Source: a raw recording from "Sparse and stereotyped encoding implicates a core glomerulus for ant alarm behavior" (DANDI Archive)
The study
The authors image odour-evoked calcium signals in the antennal lobe, the brain's first smell centre, of living clonal raider ants (Ooceraea biroi). They ask how alarm pheromones are represented across its glomeruli and how alike this is between individuals.

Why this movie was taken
It is one of many recordings in which an ant gets one odour (an alarm pheromone, a general odorant or paraffin oil as control); nobody chose it for what it shows. Here a worker, 98-104 days into adulthood, gets the alarm pheromone 6-methyl-5-hepten-2-one (0.75%) from 2.3 to 7.3 s. Olfactory sensory neurons express GCaMP6s (brighter when calcium rises); their axons end in the glomeruli. Two-photon imaging of the right lobe; up is lateral, right is anterior, though the picture may be rotated or mirrored. Left: fluorescence, dim planes brightened. Right: rise over the first two volumes, black 0% or less to white +150%; falls are not shown. Both are maximum projections of 8 of 33 planes (35-140 µm deep, 15 µm apart), so depth is lost. 40 volumes, about 1.2 s apart, 0-47.18 s; 0.385 µm per pixel. Sideways movement was cancelled, but depth drift, remaining movement and bleaching were not; movement or drift can cause speckle, patches or bright edges on the right.

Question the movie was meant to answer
Does fluorescence in the lobe change around the odour, and if so where, when and for how long?

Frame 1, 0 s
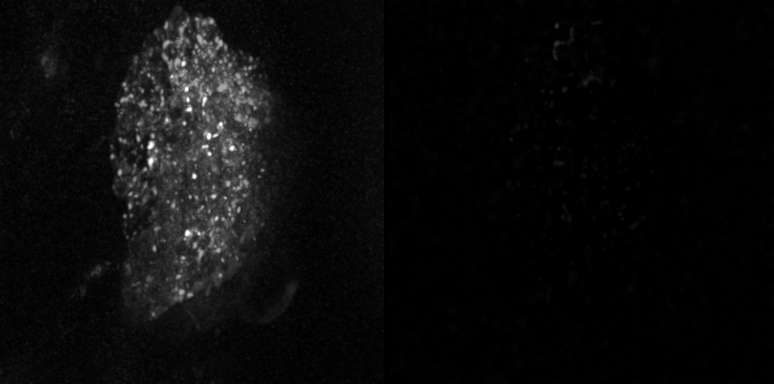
The antennal lobe is resting before the odour arrives, and its fluorescence comes from the axons of olfactory sensory neurons whose cell bodies lie in the antenna. In clonal raider ants, as known from other work, each such neuron generally uses one odorant receptor along with the co-receptor Orco, and axons sharing a receptor converge on one of about 500 glomeruli. When an odour opens those receptors, the neurons fire, calcium enters their terminals and GCaMP6s brightens. The signal therefore reports input to the lobe, rather than the activity of the local interneurons or the projection neurons that carry the output. The experiment asks which glomeruli 6-methyl-5-hepten-2-one recruits, a few or many, and for how long.

At 0 s the axon-filled neuropil already glows across the whole lobe, from resting calcium and indicator content, so brightness here does not mean activation. Many intense puncta dot it; these are probably axonal swellings or clumped indicator, perhaps with autofluorescent material in this old worker. Individual glomeruli are hard to separate in the depth projection. The response map holds only faint specks and short edges with no glomerulus-sized patch, as expected because this volume is part of its own baseline.

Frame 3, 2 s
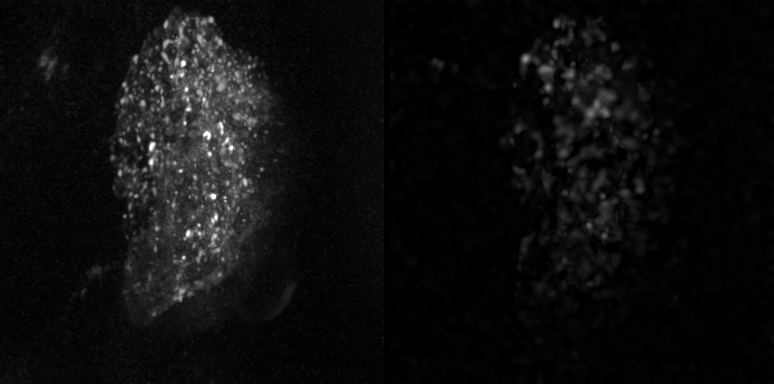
The lobe has moved at about the moment the odour switches on, so a first sensory response cannot yet be separated from that movement. This third volume begins about 0.1 s after the 2.3 s onset and is the first outside the baseline. Scattered modest rises now fill much of the lobe, strongest in the upper (nominally lateral) half, where a few blurred patches approach glomerular size.

If 6-methyl-5-hepten-2-one has already reached the antenna, calcium could be starting to enter terminals in those upper glomeruli. However, the mesh of small rises elsewhere looks more like tissue shift: some bright puncta have faded or changed place while others have appeared, and a structure outside the lobe also brightens. The brain has probably moved in depth, perhaps because the ant moved, bringing different axons into the imaged planes. A true response should stand out as a fixed, glomerulus-sized patch that follows its own time course while the mesh around it fluctuates.

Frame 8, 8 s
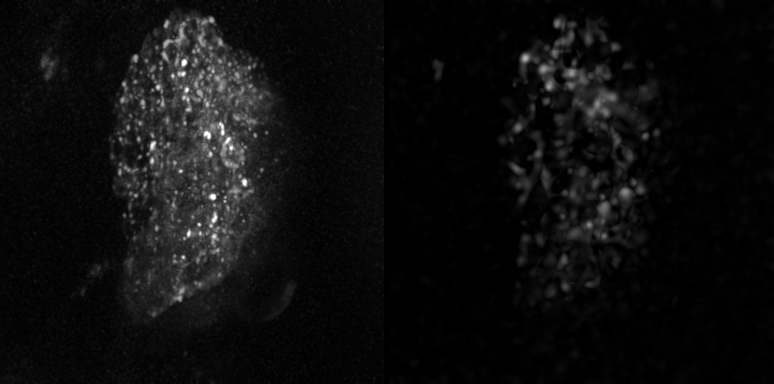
One glomerulus on the nominally anterior side of the lobe starts to brighten as the odour ends, while most of the lobe-wide change still looks like displaced tissue. Its ring-shaped outline, already faintly visible at rest, gains about 17% over its starting fluorescence at 7 s and 22% at 8 s, and the tissue around it stays level. The outline does not shift, so calcium is probably entering its axons rather than a brighter rim sliding into view. A rise that becomes clear about 5 s after onset is slow for receptors opened directly by 6-methyl-5-hepten-2-one; the odour may have built up slowly at the antenna.

The broad upper (nominally lateral) patch is a weaker candidate, although it is strong at 4 s, just over a second after onset. It dips at 5 s and is almost back at 6 s, in step with the mesh of small rises around it. Its core brightens, but the patch as a whole loses a little fluorescence, as displaced tissue would. The mesh remains after offset, and further spots in the lower half persist with it.

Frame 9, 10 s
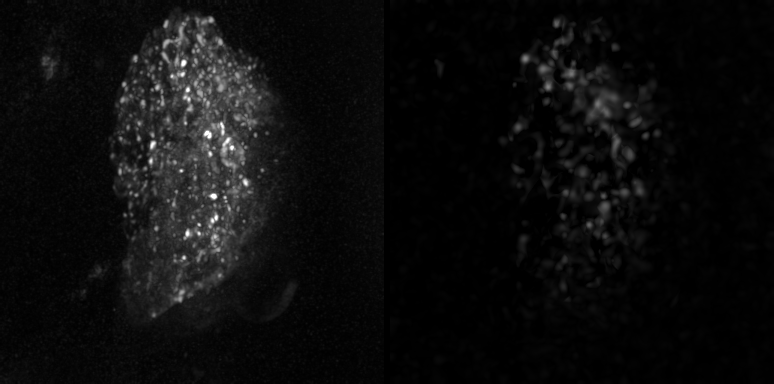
The ring-shaped glomerulus keeps brightening while the rest of the lobe fades, so its signal now separates from the movement. About 2.4 s after odour offset it stands roughly 26% above its starting fluorescence, up from 22%, whereas the mesh drops by a third or more across the lobe within one volume. Two bright spots in the lower half dim and the structure outside the lobe weakens, as expected if the brain is moving back partway toward its starting depth. Calcium still building up in the ring's axons explains opposite changes better than one shared shift does. Lingering odour at the antenna or slowly closing receptors could keep those neurons firing.

The broad upper patch dims with the mesh, though less, and keeps its place and outline. Several small upper spots persist and new ones appear beside the patch, so the tissue has not fully returned and the patch remains unproven as an odour response.

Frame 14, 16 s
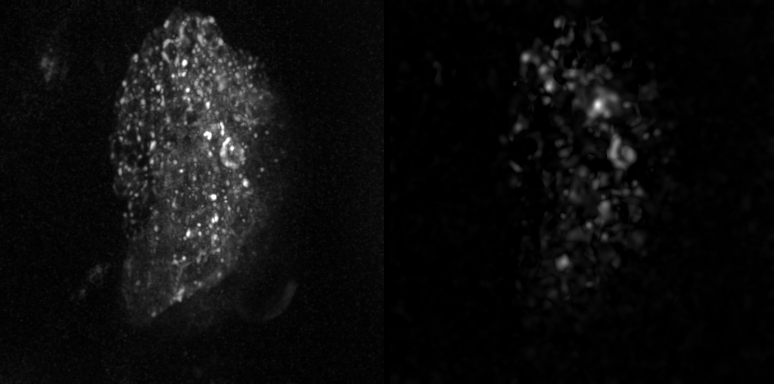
The ring-shaped glomerulus continues to take up calcium well after the odour has ended. It steps up to about 40% above its starting fluorescence at 11 s and reaches nearly 50% by 16 s, in the same place and with the same outline, while the tissue just around it stays level or dims slightly. In two steadier recordings of this ant given the same odour, the same glomerulus also reaches half its rise at about 11-12 s, which makes a chance movement an unlikely cause here. The late climb could reflect lingering odour, receptors that close slowly, or a slow change in excitability at the terminals; the fluorescence does not tell these apart.

The mesh changes little over these volumes. The broad upper patch gains an intense core by 16 s after weakening at 13 s, but its total fluorescence does not rise and the matching place stays silent in the other two recordings, so movement probably explains most of it. A compact spot in the lower lobe appears within one volume at 15 s and then dims slightly, either a brief local calcium rise or a swelling entering the plane.

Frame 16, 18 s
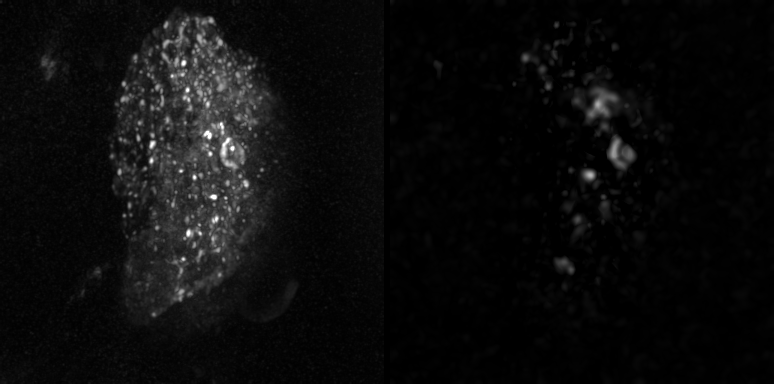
The lobe has probably shifted back closer to its starting depth, and the ring-shaped glomerulus comes through unchanged. Between 17 and 18 s the mesh of small rises collapses across the lobe within one volume, while puncta in the fluorescence rearrange. Calcium clearing from hundreds of unrelated axons would hardly be so synchronous, which supports movement as the mesh's main cause.

The ring holds about 50% above its starting fluorescence nearly 11 s after odour offset. A lasting displacement should have shrunk as the tissue moved back, so its axons are probably holding raised calcium. The broad upper patch also stays in place, but its intense core fades by 17 s.

A new compact spot near the lobe's middle appears as the mesh vanishes, so it may be a bright swelling moved into an imaged plane rather than newly firing axons.

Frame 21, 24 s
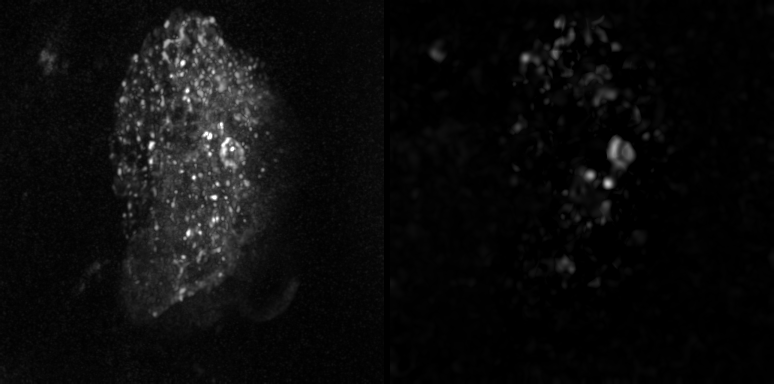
The broad upper patch is losing its raised signal while the ring-shaped glomerulus holds its own, so the two are not following one shared decay. The patch drops sharply between 19 and 21 s, 12-14 s after offset, and is only fragments by 24 s. Its drop coincides with a dip in the mesh, although it keeps fading as the mesh and the structure outside the lobe rise again. As a whole it is now dimmer than at the start, which fits tissue leaving the imaged planes better than calcium clearing to rest.

The ring stays about 50% above its starting fluorescence nearly 17 s after offset. Its outline has not moved, and both its rim and its interior are brighter than before the odour while the tissue around it has dimmed slightly. Sustained calcium in its axons is the best explanation, probably from continued firing, since GCaMP6s alone would fade within a few seconds.

A second compact spot appears beside the mid-lobe one at 23 s and strengthens at 24 s. Local firing is possible, as is a swelling drifting into the plane.

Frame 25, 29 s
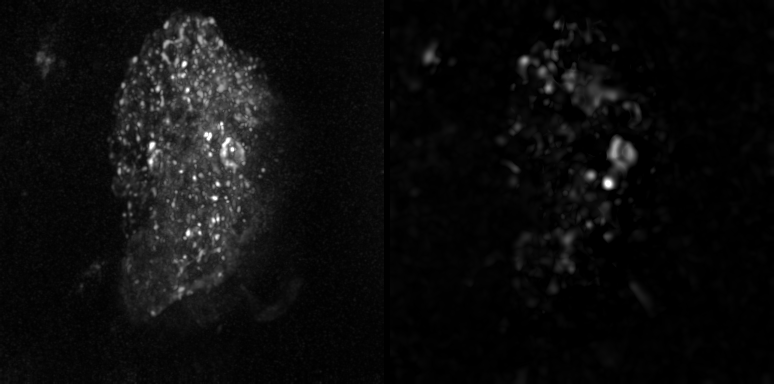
The ring-shaped glomerulus and two compact mid-lobe spots hold raised signals while the rest of the lobe briefly returns close to baseline. At 25 s the mesh nearly vanishes and the structure outside the lobe fades, so the brain has probably moved back near its starting depth. The ring does not change, staying 50-60% above its starting fluorescence, which is hard to explain by a displaced rim and supports calcium held in its axons since the odour.

The brighter spot keeps strengthening through the quiet spell, to about 28 s, and has more than doubled its starting fluorescence. Such a steady climb without matching movement suggests calcium in one swelling or a few terminals, though slow local drift is possible. Its late onset gives little reason to link it to 6-methyl-5-hepten-2-one. The other spot is slowly fading.

By 29 s, nearly 22 s after offset, the mesh and the outside structure surge again, suggesting another shift. The broad upper patch brightens with them, as movement predicts.

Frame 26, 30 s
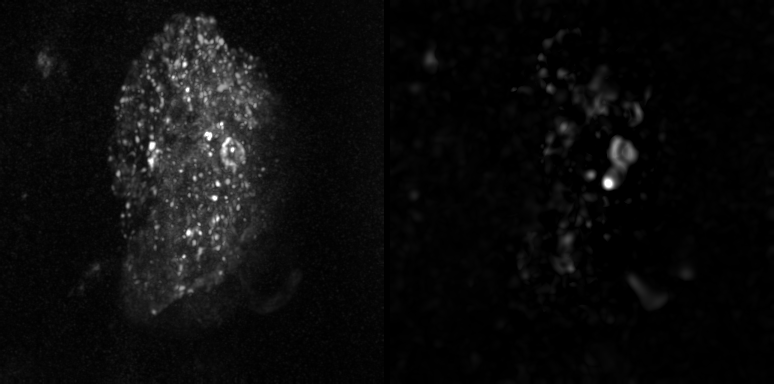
The brain has probably moved again, to a different position rather than straight back to where it started. Within one volume the upper mesh and the broad upper patch dim together, as does the structure outside the upper lobe, and small puncta rearrange. Meanwhile a curved structure beyond the lower end of the lobe, faint at 29 s, brightens and lengthens. Such opposite changes at the two ends suggest a tilt or uneven depth shift, and the patch's fall with the mesh again favours movement over calcium clearing.

The ring-shaped glomerulus scarcely changes through this shift, nearly 23 s after offset, as expected if its axons still hold raised calcium. The brighter mid-lobe spot gains a little more and the smaller one is steady. A weak glow between the brighter spot and the ring becomes clearer, perhaps neighbouring axons, but one volume cannot establish spread. Nothing here looks like a renewed response to 6-methyl-5-hepten-2-one.

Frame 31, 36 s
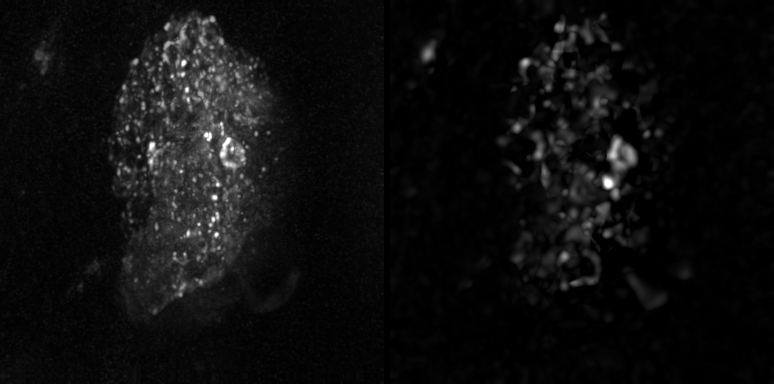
The brain has probably shifted again after a quieter spell, while the ring-shaped glomerulus and its bright neighbouring spot keep their raised signal. The mesh thins to its sparsest at 34 s, then starts to return at 35 s and surges across the lobe at 36 s. Curved, rim-like edges appear in both halves, and the fluorescence puncta dim and rearrange. Axons of unrelated receptor types would hardly all fire together 29 s after offset without a stimulus, so newly imaged tissue is the better explanation. The broad upper patch again rises with the mesh, as movement predicts. The structure outside the upper lobe brightens at 34 s while the mesh is low, so it is only a loose gauge of movement.

The ring stays 53-58% above its starting fluorescence through the quiet spell, when movement contributes least. It reaches about 66% in the surge and its rim looks thicker, so that small extra step is probably displacement. The smaller mid-lobe spot keeps fading slowly rather than vanishing, and another compact spot appears just below the bright one at 35 s. Nothing points to a renewed odour response.

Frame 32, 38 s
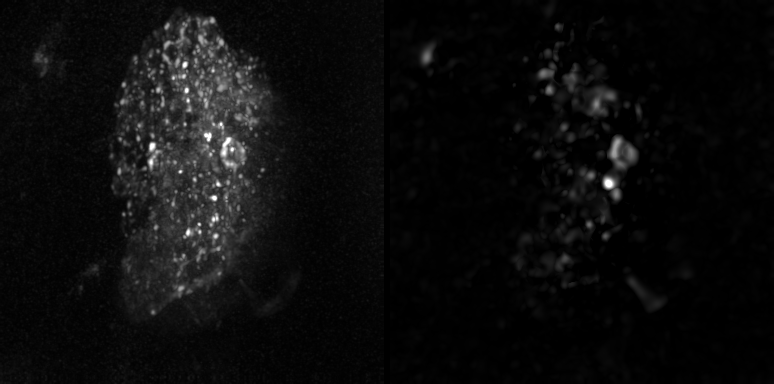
The brain has probably moved back toward an earlier position, and the ring-shaped glomerulus and its bright neighbour again come through with their raised signal. Within one volume the mesh that surged at 36 s collapses, the rim-like edges in both halves vanish and the fluorescence puncta rearrange. Calcium would rarely clear from so many unrelated axons in about 1.2 s, and GCaMP6s itself decays slowly, so displaced tissue remains the better explanation. The ring loses only the small extra brightness it gained in the surge and returns to just over 50% above its starting fluorescence, about 30 s after offset.

The broad upper patch does not fall with the mesh this time. It holds or slightly strengthens and looks more coherent, so it does not simply mirror the mesh. It could be tissue at a depth that shifts differently from its surroundings, or less likely a glomerulus whose terminals hold fluctuating calcium. Nothing here looks like a renewed response to 6-methyl-5-hepten-2-one.

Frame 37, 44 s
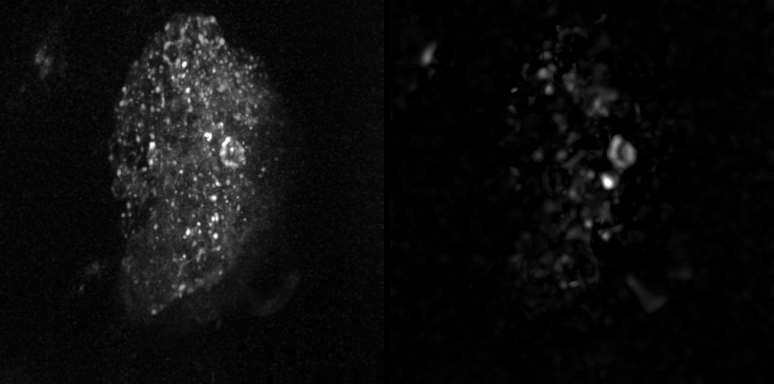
The brain has probably made another brief shift and partial return, while the ring-shaped glomerulus keeps its raised signal. At 39 s the mesh thins across the lobe within one volume, the structure outside the upper lobe dims and the curved one beyond the lower end brightens slightly, the same opposite pattern that suggested a tilt at 30 s. From 40 s the mesh returns, first mainly in the lower half, and then stays fairly steady. The broad upper patch almost disappears at 39 s and partly recovers by 41 s, so movement again explains most of its changes.

The ring varies only between about 53 and 61% above its starting fluorescence, about 36 s after offset, so calcium in its axons has still not visibly begun to clear. The bright spot declines slightly over these volumes. The small spot just below it fades from 40 s and is almost gone by 44 s, which could be calcium clearing or a swelling leaving the imaged plane. Neither shows a renewed response to 6-methyl-5-hepten-2-one.

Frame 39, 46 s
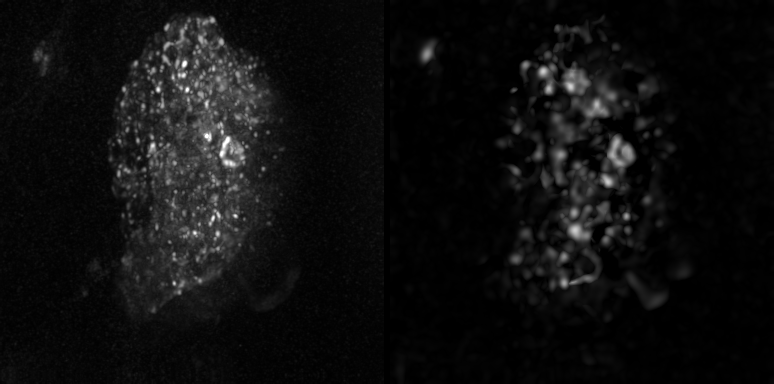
The brain has probably shifted again, and this time the bright mid-lobe spot changes with it. The mesh thickens modestly at 45 s, then surges through both halves at 46 s as fluorescence puncta fade and rearrange, especially in the lower lobe. A curved edge there sharpens and the broad upper patch brightens again, both as expected if different tissue enters the imaged planes. Simultaneous firing of many receptor types nearly 39 s after odour offset is less likely.

The bright spot declines a little to 45 s, then loses over a third of its remaining rise within one volume. Slow clearance of calcium could explain the gradual part, but the abrupt part coincides with the shift and is probably a swelling partly leaving its plane.

The ring-shaped glomerulus holds about 60% above its starting fluorescence through the surge. Its inner outline changes slightly, so different tissue is now in view there too, yet its total stays level, as sustained calcium predicts. Nothing points to a renewed response to 6-methyl-5-hepten-2-one.

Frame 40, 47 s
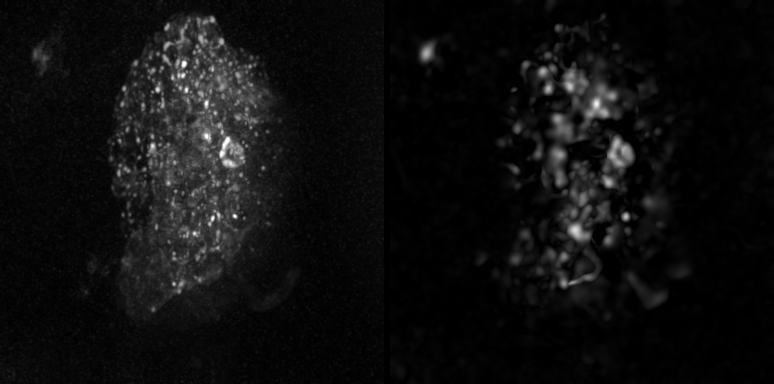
The recording ends with the ring-shaped glomerulus still raised, about 60% above its starting fluorescence nearly 40 s after odour offset. The brain has probably stayed in its displaced position, with only local readjustment, because most of the mesh that surged at 46 s remains, and so does the structure outside the lobe. The broad upper patch gains a brighter core as a bright punctum appears at about the same place in the fluorescence, which suggests an axonal swelling entering the imaged plane more than a whole glomerulus filling with calcium. A blurred patch in the middle of the lobe also strengthens and a compact lower spot brightens.

Across the movie, this one glomerulus gives the best evidence of a sensory response: it rose from late in the odour, passed half its plateau at about 11 s and never clearly decayed, through repeated shifts that scarcely altered it. The same late, lasting rise follows the same odour in two steadier recordings of this ant. The faster changes elsewhere follow movement too closely to read, so weak or brief responses could still be hidden.

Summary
Olfactory sensory neurons carry odour information from the antenna into the antennal lobe, where, as known from other work, axons sharing a receptor converge on one glomerulus. GCaMP6s in these axons reports calcium in this input, not the lobe's output. At 0 s the resting lobe already glowed and held many bright puncta. At 2 s, about when 6-methyl-5-hepten-2-one arrived, scattered rises appeared lobe-wide, probably because the brain moved. One ring-shaped glomerulus, faintly visible at rest, began to brighten at about 7 s. It passed half its rise near 11 s, stood about 50% above its starting level by 16-18 s and stayed 50-65% above it to 47 s, while the tissue around it slowly dimmed. A broad upper patch was strong at 4 s, fluctuated, faded by 24 s and returned at 29, 36-38 and 46-47 s, mostly with the surrounding mesh. A compact spot near the ring appeared at 23 s, climbed until about 30 s, declined slowly from about 39 s and fell abruptly at 46 s. Synchronous surges and collapses of the mesh, notably at 18, 25, 29, 36, 38-39 and 46 s, show that the brain kept shifting, probably in depth.

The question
Yes, in one glomerulus. The ring, on the nominally anterior side of the lobe, rises from late in the odour (about 7 s), is half risen at 11 s and is still raised at 47 s, nearly 40 s after offset. Its outline stays in place and its signal barely follows the shifts. In two steadier recordings of this ant, the same glomerulus shows the same delayed, lasting rise, by about 60% to the same dose and nearly 100% to a stronger one. I looked at no paraffin-oil trial, so the link to the odour itself, rather than to the trial, is strong but not proven. The lobe-wide rises from 2 s, including the upper patch at 4 s, are mostly movement: the matching place stays silent in the other two recordings. A weak or brief response elsewhere could be hidden.

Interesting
1. The ring's response outlasts a 5 s odour by nearly 40 s. In projection neurons of another ant, responses usually return to baseline within several seconds of offset (PMC2841603). Lingering odour, slowly closing receptors or persistent firing could sustain it. That the rise is real is likely; the cause is open. Recording the sensory neurons at the antenna while measuring odour at the ant, with paraffin-oil trials, would separate these.

2. This glomerulus brightens more at its rim than at its centre here. Sensory axons may end mainly in its outer layer, but in the recording with the stronger dose the centre fills as well, so the ring may partly reflect which depths were imaged. Confidence is low. High-resolution single planes with axonal and synaptic labels would test it.

3. The brain seems to move at about odour onset. The ant may have reacted to the alarm pheromone, but the two steadier recordings show no such jump, and later shifts here occur without odour. A puff of air is a less likely trigger, since in this laboratory's published setup an odour vial is switched into a constant air stream (PMC11265976). A link to the odour is speculative. Filming the antennae and body during randomised pheromone and paraffin-oil trials would test it.

